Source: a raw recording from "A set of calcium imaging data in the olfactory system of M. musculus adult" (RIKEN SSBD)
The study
The collection holds in vivo two-photon GCaMP recordings from the olfactory system of living adult mice: sensory neuron cell bodies, their axon terminals in olfactory bulb glomeruli, and mitral/tufted cells. It was made to compare activity during nasal airflow and during odors at several dilutions.

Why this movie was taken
It is one of several repeats in an airflow series (rates 50 to 300, probably mL/min), here rate 300, field posterior2, trial 3. It films olfactory sensory neuron axon terminals in glomeruli; the GCaMP variant is not recorded. Both panels show the same 509 x 509 µm field. Left: fluorescence in gray, lightly smoothed. Right: dF/F against the mean of 0-9 s: black no change, red +12%, yellow +32%, white +60% or more, blue -10%, cyan -20%. There are 104 frames, 0.429 s apart, each a 3-frame running mean, covering 0.0 to 44.2 s of a 45 s recording. Stimulus times are not recorded; an onset near 13 s is only inferred from sampled trials of the series, and no end time is given. Motion and bleaching are not corrected. Single sniffs cannot be resolved, and fast flicker or banding may be aliasing.

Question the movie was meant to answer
Does fluorescence in the glomeruli change during nasal airflow without a listed odor, and if so where and when?

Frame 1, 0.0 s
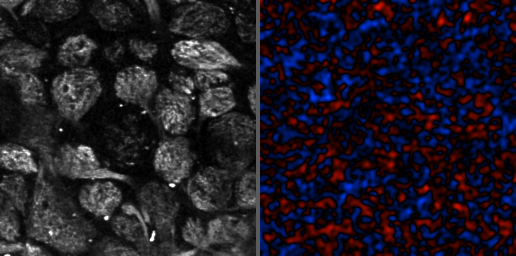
Each rounded patch here is a glomerulus, a ball of neuropil where the axons of olfactory sensory neurons end on the dendrites of mitral, tufted and periglomerular cells. Known from other work, the axons entering one glomerulus come from neurons expressing the same odorant receptor, so each patch reports one receptor type. Action potentials open presynaptic calcium channels, and calcium binding brightens GCaMP in the terminals as they release glutamate. Many of these neurons also respond to mechanical pressure, probably through the same cAMP cascade that odorants use, so airflow alone might drive some glomeruli; faster sniffing or trace odor in the air stream could do so too.

The terminals are now at rest. Resting GCaMP fluorescence outlines several dozen glomeruli, with axon fascicles tapering into some of them, and the dark gaps between are probably periglomerular cell bodies and vessels, which lack the sensor. Brightness differs between glomeruli, but that may reflect sensor level, axon density or depth as much as resting calcium. The dF/F map shows only fine positive and negative speckle that follows no glomerular outline, as expected from photon noise, so no receptor type is detectably more active than its own baseline average.

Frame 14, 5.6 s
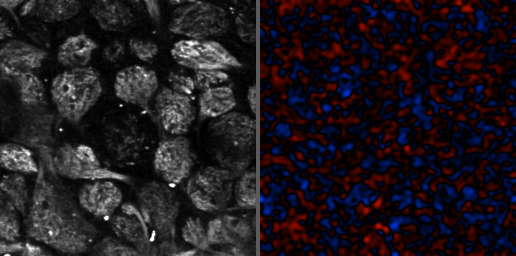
The sensory axon terminals stay at rest, with no glomerulus making a sustained calcium change over these 5.6 s. The resting outlines and axon fascicles hold their shape and brightness, and dF/F remains a weak mixture of rises and falls. Faint positive patches overlap a few glomeruli for a second or so, but they are no stronger than the flicker elsewhere, so they cannot be read as receptor-specific activity.

The mouse is presumably still breathing through its nose, and in other work breathing alone can modulate these terminals with each sniff. Any such rhythm would be blurred here by the slow sampling and running mean, so the flat map argues against a large or lasting shift in drive, not against ongoing release. Because these seconds belong to the baseline itself, values near zero are partly built in; their use is to show how stable the terminals are before the inferred airflow onset.

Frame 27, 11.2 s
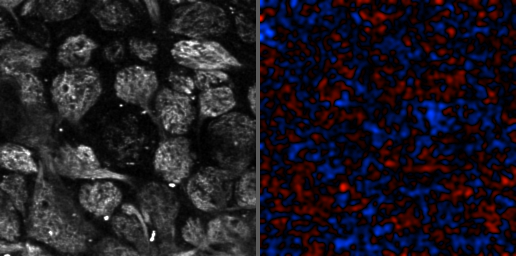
The sensory axon terminals remain near rest, and no glomerulus has switched into a clear, sustained calcium rise. The fascicles and glomerular outlines keep their form and resting brightness, and no glomerulus departs from its average by more than a few percent. The last two seconds lie outside the 0-9 s baseline, so this flatness is no longer partly built in and shows that presynaptic drive is still close to its earlier average.

The one possible exception is a round glomerulus right of centre, whose average sits about 3% low at 8.6 s, eases to about 1%, and is about 4% low at 11.2 s. That is only about two to three times its own baseline flicker. If real, it could mean slightly less firing or more presynaptic inhibition; in other work dopamine from short-axon cells inhibits these terminals through D2 receptors (PMC7304284), and GABA acts there through GABA-B receptors. Weak rises and dips elsewhere form horizontal bands crossing several glomeruli, which fits breathing-related motion or aliasing better than receptor identity. The inferred airflow onset has not yet been reached.

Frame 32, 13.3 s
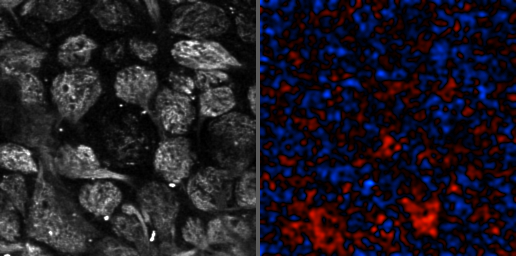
The sensory axon terminals of at least two glomeruli have begun to take up calcium, the first change here that follows anatomy. At 12.9 s neither stood clear of the flicker; by 13.3 s dF/F averages about 5% across the large glomerulus at lower left and the dim one at lower centre, beside the bright axon fascicle, with patches nearer 10%. A rise of about 3% in the very dim central glomerulus is less certain, because its low resting signal makes it noisier.

Most other glomeruli, including the brightest, stay flat, which argues against a field-wide brightness or focus shift. Olfactory neurons of a few receptor types are probably firing more, and releasing more glutamate. The timing matches the inferred airflow onset, but pressure, trace odor and altered sniffing all remain possible; the running mean blurs the true start by about one frame. The earlier dip right of centre is now within flicker.

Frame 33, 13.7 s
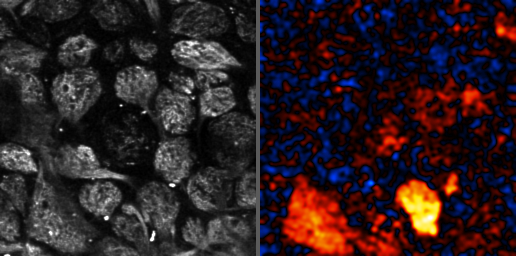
Calcium is climbing steeply in the axon terminals of the two glomeruli that started first, which supports a receptor-specific response. Within one frame the lower-centre glomerulus goes from about 5% to 30% above baseline, enough to brighten its resting image by two-thirds, while the large lower-left one reaches about 15%. Both rises fill the glomerulus and stop near its border, as expected if many converging axons of one receptor type fire together and open their presynaptic calcium channels. The gap in amplitude may reflect stronger drive, but dF/F also depends on resting calcium and background, so it does not rank firing rates.

Other terminals join in the same frame: a narrow strip beside the lower-centre glomerulus, perhaps a small glomerulus of its own, reaches about 20%, and one at the bottom edge and a dim one at the upper right edge reach about 10%. Weaker rises of 3-7% appear in the glomerulus right of centre, its right-hand neighbour and the very dim central one. Many neighbours stay flat, so shared motion or focus shift is an unlikely cause. Fast, selective recruitment fits airflow sensitivity, but also trace odor or a changed sniff.

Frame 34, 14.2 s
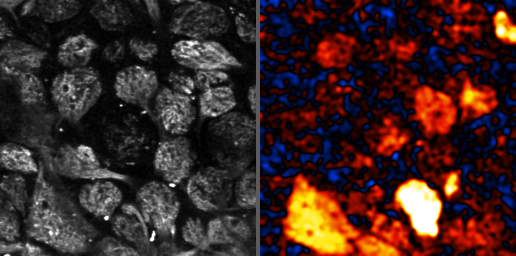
The response is both strengthening and spreading to more receptor types, but it remains selective. Terminals in the lower-centre glomerulus keep accumulating calcium, and most of it now reaches or passes the 60% ceiling of dF/F, while the large lower-left one climbs to about 30%. The upper rim of the lower-centre glomerulus still lags its lower part; uneven axon input could do this, but so could line-by-line scanning during a steep rise.

The strip beside it doubles to nearly 50%, the small glomerulus at the upper right edge rises to about 40%, and the one at the bottom edge to about 20-25%. The glomerulus right of centre and its right-hand neighbour now fill with clear rises of about 13% and 19%, and the upper left row begins at under 10%. The very dim central glomerulus reaches only about 10%.

Later or smaller rises probably reflect receptor types with weaker drive, since GCaMP needs more calcium to emerge from noise. Several bright glomeruli stay flat, so strong sensor signal alone does not produce a response.

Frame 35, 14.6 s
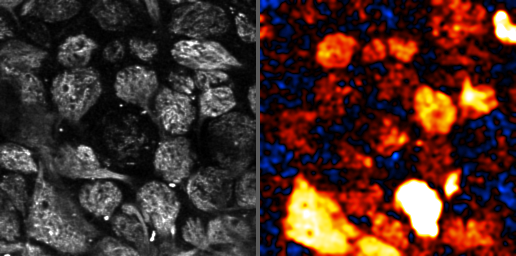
The sensory axon terminals are still gaining calcium, and weaker-responding receptor types are now emerging. In the upper left row, the round glomerulus roughly doubles to about 15-20% dF/F, and two smaller neighbours, barely above flicker before, now fill to their borders at about 10-20%. The glomerulus right of centre climbs to about 25%, its right-hand neighbour to about 35%, and the large lower-left one to about 40-45%. The small one at the upper right edge and the narrow strip at lower centre reach the 60% ceiling.

The lower-centre glomerulus is now at the ceiling throughout, so its upper rim's lag was brief. Its fluorescence image is still brightening steeply, so calcium there has not levelled off. A small spot inside the glomerulus right of centre rises less, perhaps a pocket of dendrites or a vessel with few sensory axons.

A climb lasting over a second probably reflects calcium building up across repeated spikes or sniffs, stretched by GCaMP kinetics and averaging. The brightest upper-right glomerulus and the large round one at upper left rise by only about 5%, so the response remains selective. The very dim central one keeps only a patchy rise of about 10%.

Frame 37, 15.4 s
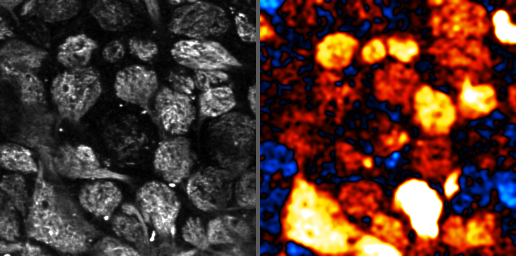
The response in the sensory axon terminals is now going both ways: more receptor types gain calcium while a few glomeruli fall below baseline. The upper-left trio climbs fastest, from about 10-20% to 30-40% dF/F, so these later starters are catching up. The large lower-left glomerulus has stopped rising and the one right of centre gains only a little more, to about 35%, as if calcium entry there is nearing balance with clearance. Under its dF/F ceiling, the lower-centre glomerulus also stops brightening, at close to four times its resting image. Weak rises of about 10% now fill the round glomerulus just below the trio and the brightest upper-right one, which is no longer flat.

Terminals at the upper left corner and in a glomerulus at the lower right edge dim by about 12-16%, and one at the left edge by about 5%, largely within their outlines. This opposite sign argues against a uniform brightness shift, and the tissue has moved sideways by far less than 1 µm, too little to dim whole glomeruli evenly. Less tonic firing, perhaps as airflow clears background odor, or presynaptic inhibition could explain it, although a local change in focus near the field's edge is not excluded.

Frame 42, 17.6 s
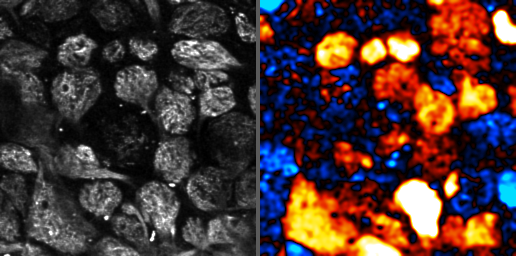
The response in the sensory axon terminals has passed from recruitment into divergent time courses. Calcium in the early responders falls: the large lower-left glomerulus from about 45% to 30% dF/F, the one right of centre from about 35% to 23%, and its right-hand neighbour from about 43% to 31%. The lower-centre glomerulus still fills the dF/F ceiling, but its fluorescence image dims, losing about 15% of what it had gained. Meanwhile the two smaller members of the upper-left trio keep climbing, to about 45-55%, and the round one holds near 30%.

Early responders are probably adapting: in other work, habituation of glomerular responses to long odor stimulation was traced to the sensory neurons in the nose rather than to their terminals (PMC4585128), and calcium feedback on the transduction channels is a likely route. Presynaptic inhibition could add to it. A weakening stimulus would more likely lower all of them, though slow GCaMP decay could mask that.

Weak rises in the round glomerulus beside the lower-left one and across the left-centre neuropil fade. The dips at the lower right edge and upper left corner reach the -20% floor of the scale, the left-edge dip deepens to about -11%, and a dim glomerulus at the right edge and a small one beside the right-of-centre responders join at about -5 to -10%. Suppression away from the field's edge makes local edge drift less sufficient, but slow focus change or bleaching could still contribute.

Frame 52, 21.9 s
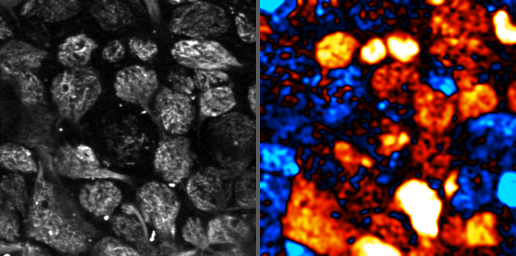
Calcium is falling at different rates in the sensory axon terminals, strengthening the case for receptor-specific adaptation. The large lower-left glomerulus declines gradually from about 30% to 17% dF/F and the one right of centre from about 23% to 13%. The lower-centre glomerulus adapts too: it remains at the dF/F ceiling, but its fluorescence image has now lost about a third of its peak gain. The upper-left trio instead peaks near 20 s, with its two smaller members around 55-60%, and has eased only slightly since. GCaMP decay alone should not last this long, so firing or calcium entry is probably waning slowly rather than stopping.

Suppression deepens in parallel: the left-edge glomerulus reaches about -15%, the small one beside the right-of-centre responders about -10%, and weaker dips grow in the dim right-edge one and the lower part of the large round upper-left one. The lower right edge and upper left corner stay at the -20% floor. Reduced tonic drive or presynaptic inhibition could explain this; gradual focus change or bleaching may add a little. The bright cap of the left-centre glomerulus instead strengthens slightly. The patches in the very dim central glomerulus also strengthen, but fixed negative spots beside them suggest that a small tissue shift contributes.

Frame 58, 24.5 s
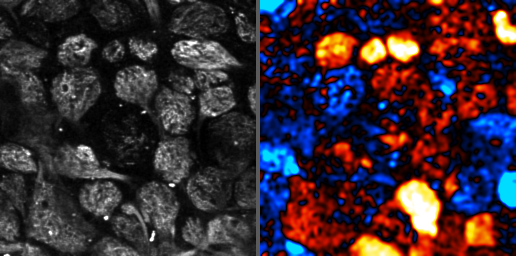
The sensory axon terminals now lose calcium together, after about 10 s in which each receptor type followed its own time course. Little changes in most of them until about 23.6 s. Then, within two frames, the large lower-left glomerulus halves from about 14% to 7% dF/F, the right-of-centre pair drops from about 9% and 17% to 4% and 6%, the bottom-edge glomerulus falls from about 50% to 39%, and the round member of the upper-left trio, which had held almost steady, falls from about 30% to 21%. The lower-centre glomerulus drops below the 60% ceiling, and its fluorescence image, which had been sinking slowly, dims faster. The narrow strip at lower centre had already begun to fall about a second earlier.

This synchrony fits a loss of shared drive better than adaptation alone. Airflow may have ended near 23-24 s, leaving pumps and exchangers to clear calcium while GCaMP unbinds it, but a change in sniffing is also possible.

The suppressed terminals at the left edge, lower right edge and upper left corner do not rebound, and the large round upper-left glomerulus dims further. Their recovery may be slow. The field as a whole dims by only about 1%, too little to explain the fall.

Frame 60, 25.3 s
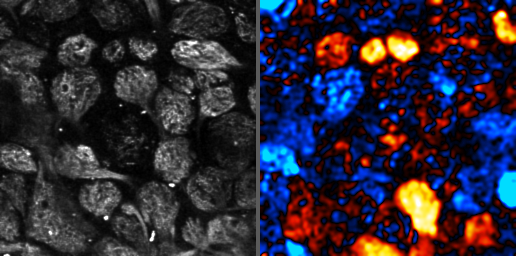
The sensory axon terminals keep losing calcium, so the drop that began near 23.6 s was no passing dip. In the lower-centre glomerulus, dF/F falls from about 53% to 40%, evenly enough to suggest its axons are losing drive together. The small glomerulus at the upper right edge falls from about 52% to 33%, and the bottom-edge one from about 39% to 27%. The leftmost of the upper-left trio halves to about 11%, while its two smaller neighbours keep most of their signal, at about 37% and 48%. The right-of-centre pair and the round glomerulus below the trio are back at baseline, and the large lower-left one is down to about 4%.

Reduced firing with calcium extrusion remains the likeliest cause, and airflow ending would fit. The unequal decay suggests that residual drive or clearance differs between receptor types.

The large round upper-left glomerulus now dips through most of its area, to about -10%, twice as deep as two frames before, and weak dips spread in the left-centre neuropil. The field as a whole dims by only about 1%, so this looks like a local post-stimulus suppression, although a small focus change cannot be excluded. The edge and corner dips still show no clear rebound.

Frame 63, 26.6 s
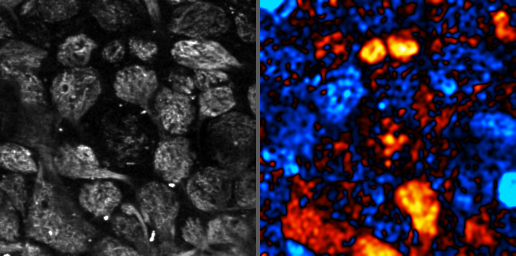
The sensory axon terminals no longer share one decline: most keep clearing calcium while the large lower-left glomerulus starts to regain it. Its dF/F bottoms out near 4% at about 25 s and climbs to about 6-8%, mainly through its lower part, a small rise but beyond its flicker. Meanwhile the lower-centre glomerulus falls from about 40% to 23%, the small one at the upper right edge roughly halves to 15%, and the leftmost of the upper-left trio sinks to about 3%. Its two smaller neighbours lose less in proportion, to about 29% and 34%.

The rebound cannot be slow clearance or GCaMP decay, so calcium entry has probably risen again in that receptor type, through a sniff, residual trace odor or relief from presynaptic inhibition. If airflow has ended, its terminals are still being driven some other way.

The left-edge dip halves, from about -15% to -7%, its first sign of recovery, which bleaching would not produce. The lower-right-edge dip stays at the -20% floor of the scale, but its fluorescence image starts to brighten too. The tissue hardly moves over these frames, so a sideways shift does not explain the reversals. Suppression in the large round upper-left glomerulus persists.

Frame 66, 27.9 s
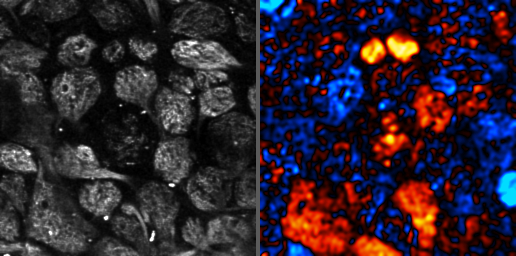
Calcium entry is rising again in the sensory axons of more than one receptor type while others keep clearing. The glomerulus right of centre, at baseline after 25 s, regains signal clearly from 27.0 s and reaches about 10% dF/F by 27.9 s, with a weaker rise to about 5% in its right-hand neighbour. The large lower-left one fills further, to about 10%. These glomeruli also declined early, so a changed sniff or residual odor may be re-exciting axons recovering from adaptation, although relief from presynaptic inhibition would look similar.

The lower-centre glomerulus meanwhile falls from about 23% to 15%, still halving about every 2 s, and the leftmost of the upper-left trio is at baseline while its two smaller neighbours hold near 30% and 38%.

Suppression eases in most places at once: the left-edge glomerulus is almost back to baseline, the large round upper-left one recovers to about -6%, and the terminals at the upper left corner and lower right edge begin to brighten, though dF/F there is still near the -20% floor. The field as a whole brightens by under 1%, so these recoveries and rebounds are local, and the simultaneous falls could not come from a brightness shift.

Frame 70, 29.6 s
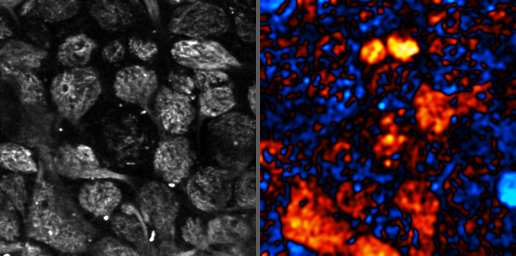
The sensory axon terminals are settling into a slow recovery in which each receptor type still follows its own course. The lower-centre glomerulus, once the strongest, keeps clearing calcium and falls from about 15% to 8% dF/F. It has been halving roughly every 2 s, a steady pace that fits calcium clearance and GCaMP unbinding after its drive stopped, though a fading residual drive could look similar. The two smaller members of the upper-left trio barely change, at about 25% and 37%, so their axons are probably still firing above baseline or clearing calcium much more slowly.

The rebounds are levelling off: the large lower-left glomerulus and the one right of centre gain only a few percent more, to about 11-13%, while the round glomerulus beside the lower-left one shows a faint rise of about 3%.

Dips in the large round upper-left glomerulus and the dim right-edge one shrink to about -2 to -3%, and the left-edge one has returned to baseline, which bleaching would not produce. This fits lifting suppression, since the field as a whole brightens by under 1%. The lower-right-edge dip is only just lifting off the -20% floor, so it recovers later than the others.

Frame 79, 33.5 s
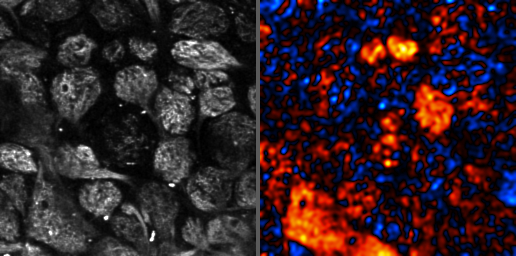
The sensory axons are returning to baseline from both directions, while two early responders stay active. The lower-centre glomerulus finishes clearing its calcium, fading from about 8% dF/F into flicker by 33.5 s. Its fall takes nearly 10 s but keeps almost the same pace throughout, as clearance after loss of drive would give. The two smaller upper-left trio members decline slowly, the left one from about 25% to 17% and the right one from about 37% to 28%, so drive or clearance there is clearly different.

The lower-right-edge dip shrinks steadily from about -18% to -8%, following the other dips after a delay. The left-edge glomerulus has crossed to a slight rise of about 5%. Lifting presynaptic inhibition or returning tonic firing would explain both, though reversible focus change at the edge remains possible.

The large lower-left glomerulus and the one right of centre rise slightly, to about 13-16%. Calcium entry there probably remains elevated, through breathing or residual odor. A slow field-wide brightening could add only about 1%, even though the left-centre neuropil also turns faintly positive.

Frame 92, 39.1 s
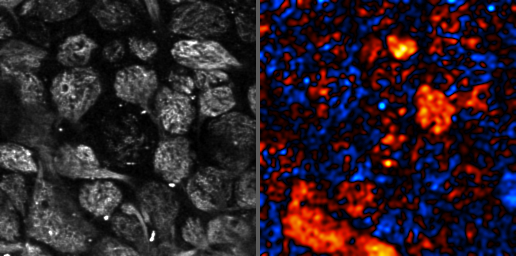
The sensory axons have settled into a small, persistent set of active receptor types, with one more dropping out. In the left of the two smaller upper-left trio members, calcium holds near 17% dF/F until about 35 s, then falls to roughly 7% by 39.1 s, while its right-hand neighbour loses only a little, from about 28% to 25%. Their drive or clearance therefore differs, although they responded almost in parallel earlier.

The glomerulus right of centre stays near 15%, and the one at the bottom edge near 20%. The large lower-left one slips in its upper part to about 8% but keeps about 14% below, and the round glomerulus beside it keeps a weak rise of about 7%. A plateau lasting around 10 s needs continued calcium entry, probably from breathing or residual odor, unless a small lasting focus shift holds part of it up.

The faint left-centre brightening does not continue, and weak dips of about 5% appear along the adjoining axon fascicle, so a progressive field-wide brightening does not explain these plateaus. The lower-right-edge dip stalls near -7%, leaving its recovery incomplete.

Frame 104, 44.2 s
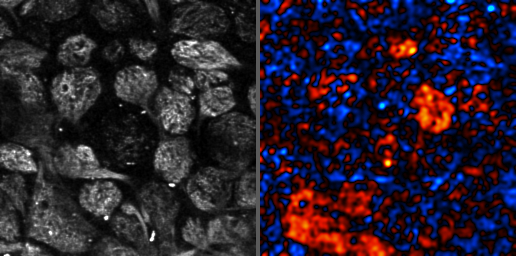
The sensory axon system ends the recording close to rest, but a few receptor types still hold calcium above baseline. In the right-hand small member of the upper-left trio, dF/F falls from about 25% to 14%, mostly after 42 s, while its left neighbour sinks into flicker, so the two differ mainly in how long their drive or clearance lasts. A glomerulus at the bottom edge, beside the large lower-left one, declines from about 20% to 12%.

The large lower-left glomerulus slips slightly further, to about 7-9%, and the one right of centre stays near 13%, so calcium entry there probably continues. A thin negative strip persists along the axon fascicle just above the round neighbour, which suggests a small lasting tissue shift; it could distort weak signals at borders, but hardly a rise filling a whole glomerulus.

The lower-right-edge dip remains near -6%, so that glomerulus has not fully recovered within the recording. Overall, the responses are selective and begin near the inferred airflow onset, but pressure, trace odor and changed sniffing remain unseparated.

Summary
Olfactory sensory neurons expressing the same receptor send their axons to shared glomeruli, where spikes open presynaptic calcium channels, GCaMP brightens and glutamate is released. The terminals stayed near rest until about 12.9 s. By 13.3-13.7 s calcium rose in the large lower-left and lower-centre glomeruli, and by 15.4 s more receptor types had joined, including the upper-left trio. The lower-centre glomerulus passed the 60% dF/F ceiling, while others dipped, two of them to the -20% floor of the scale.

From about 15.4 s the time courses diverged. Early responders sagged, probably through adaptation; even the lower-centre one, hidden by the ceiling in dF/F, lost about a third of its gain in the fluorescence image by 21.9 s. The trio kept rising until about 20 s. Most active terminals lost calcium together from about 23.6 s, as if shared drive fell. Between 25.7 and 27.9 s the lower-left glomerulus and one right of centre regained calcium while the lower-centre one kept clearing, halving about every 2 s and reaching baseline by 33.5 s. Most dips faded slowly. At 44.2 s only a few glomeruli remained raised, including those two at about 7-13%.

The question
The movie answers it largely. Fluorescence clearly changes, and the changes respect glomerular borders: the 0.0 s map is flat, at 13.7 s two glomeruli stand out, and by 21.9 s many have risen and several have dipped while neighbours change little. This selectivity and the two signs argue against a uniform brightness shift, and the tissue moves by only about half a micrometre. The three other trials at this rate give almost the same map, starting at 13.3-13.7 s and falling near 24 s, so the response is tied to the trial schedule, probably airflow on and off, although neither time is recorded. One trial at rate 50 recruits nearly the same set, with faster sagging in several glomeruli, so the set depends little on rate there. Recovery is incomplete at 44.2 s. None of these trials separates pressure from trace odor or altered sniffing.

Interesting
1. Two early responders regain calcium after 25.7 s and hold part of it to the end. Upturns at about this time recur in the other three trials at this rate, though in one the glomerulus right of centre stays below baseline. Residual odor, changed breathing or recovery from adaptation could re-excite them. I am fairly sure of the rise, unsure of its cause. Record respiration and valve times, use cleaned air, and vary airflow duration.

2. Some glomeruli fall below baseline during the response and recover over 5-20 s, and the left-edge and lower-right-edge dips recur in every trial checked. This could mean presynaptic inhibition or less tonic firing. My confidence that they are tied to the stimulus is good; in their neural cause, moderate, since focus was not controlled. Repeat with a calcium-insensitive reference, then block GABA-B and D2 receptors.

3. The lower-centre glomerulus is dim at rest yet among the strongest responders, while the brightest upper-right one rises by at most about 15%. Low resting calcium or firing may leave more room for dF/F, or receptor sensitivity may differ. The contrast is clear, its meaning uncertain. Compare lifetime-based calcium measurements across flow rates, and identify the receptors with tagged lines.

